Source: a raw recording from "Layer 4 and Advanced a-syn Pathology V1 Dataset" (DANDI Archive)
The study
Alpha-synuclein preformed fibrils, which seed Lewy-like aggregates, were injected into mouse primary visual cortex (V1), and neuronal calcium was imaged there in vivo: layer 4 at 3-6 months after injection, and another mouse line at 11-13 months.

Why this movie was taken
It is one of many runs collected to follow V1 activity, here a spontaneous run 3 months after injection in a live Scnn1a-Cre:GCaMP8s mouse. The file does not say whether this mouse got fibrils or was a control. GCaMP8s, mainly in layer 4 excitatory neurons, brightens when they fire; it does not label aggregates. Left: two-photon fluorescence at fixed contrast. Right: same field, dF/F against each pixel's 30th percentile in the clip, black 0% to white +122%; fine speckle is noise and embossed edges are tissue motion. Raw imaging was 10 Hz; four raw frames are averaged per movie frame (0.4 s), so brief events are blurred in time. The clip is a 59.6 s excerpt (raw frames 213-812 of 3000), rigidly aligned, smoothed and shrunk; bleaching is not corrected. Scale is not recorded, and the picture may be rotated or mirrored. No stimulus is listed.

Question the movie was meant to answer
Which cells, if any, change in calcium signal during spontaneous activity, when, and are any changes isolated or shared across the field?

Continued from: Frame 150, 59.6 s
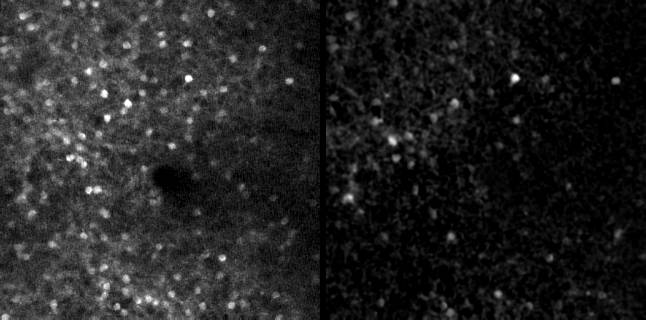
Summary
Layer 4 excitatory neurons combine thalamic and local input, and spiking admits calcium that brightens GCaMP8s until pumps and buffers clear it. Inhibition, not imaged here, probably helps keep firing sparse. Over 59.6 s, activity moved among small, changing sets of neurons while most somata stayed near baseline, and several cells fired again and again. Scattered cells were active at 0-2 s, then loose groups formed at 4-15 s. One neuron far above the vessel gap, which had fired at 8 s, stayed raised from about 15.6 to 40 s, with maxima near 17-22, 25-28 and 32-35 s and never below roughly +37% between. Another jumped at 22.8-23.2 s, rebounded at 24.4 s and fired again at 31 and 42 s. Two neighbours of the long-active cell switched on together at 34.4-34.8 s and declined together after 38-39 s. Activity then concentrated on one side of the gap at 39-43 s. A soma at the field's edge stayed raised from 44 to 56 s, while firing elsewhere became sparse and rebuilt by 55.2 s, with a final long burst lasting to about 59 s. Background signal came and went throughout, and fell far below its usual level at 4.4-7.6 s and 18.0-18.8 s.

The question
Partly answered. Many individual neurons clearly change, and strong events are mostly isolated and staggered, but the active sets overlap: the long-active neuron is strong at both 23.2 and 32.4 s, and the neuron that jumps at 23.2 s is active again at 59.6 s. The 32.4 s frame is clearest, with one intense neuron while the background is low. After local haze is subtracted, the typical pair among the 90 strongest sites has a correlation near zero, yet some pairs match closely, such as the two that start at 34.4-34.8 s (about 0.86). A broad component, largely common to both halves of the field (about 0.9), also rises and falls by some 10% around 28.0, 39.2 and 55.2 s and drops by about 20% at 5.6 and 18.4 s. The number of somata active relative to their local haze follows it only weakly, and not at all for the strongest events, so shared neuropil input, blood volume, focus and light level remain unseparated. Four-frame averaging hides exact onsets, and a minute without treatment identity cannot establish a pathology effect.

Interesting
First, one neuron stays raised for some 24 s in three surges. I am sure of the duration and that it is one cell, and fairly sure it exceeds single-spike transients. It could mean sustained spiking, hyperexcitability or slow calcium clearance. Another spontaneous run from this mouse also holds a cell raised for about 25 s, so it is not unique to this clip. Cell-attached recording with imaging would separate the causes, and identified fibril and control mice could then be compared.

Second, resting brightness does not predict activity. The long-active neuron is inconspicuous in raw fluorescence at 0.0 and 46.4 s, yet surges repeatedly, while the brightest soma at the start changes modestly at first but reaches the display maximum at 26.4 s. Indicator level or resting calcium may differ; a low baseline also inflates dF/F. I am confident of the pattern, not its cause. A calcium-insensitive co-label and the full run would test it.

Third, the field-wide falls are large and even, and bursting cells stay bright through them. The rise display hides them because it stops at 0%. The fine cell pattern is kept, giving no sign of a plane change, and 20% is far more than the roughly 1% average GFP change seen at running onset in mouse V1 (PMC12119086). Smaller falls of 15-20% occur in other runs of this dataset, including other mice, so they are not specific to this one. Withdrawal of neuropil input and loss of light both remain possible. A static red reference, z-tracking, and pupil and locomotion records would tell them apart.

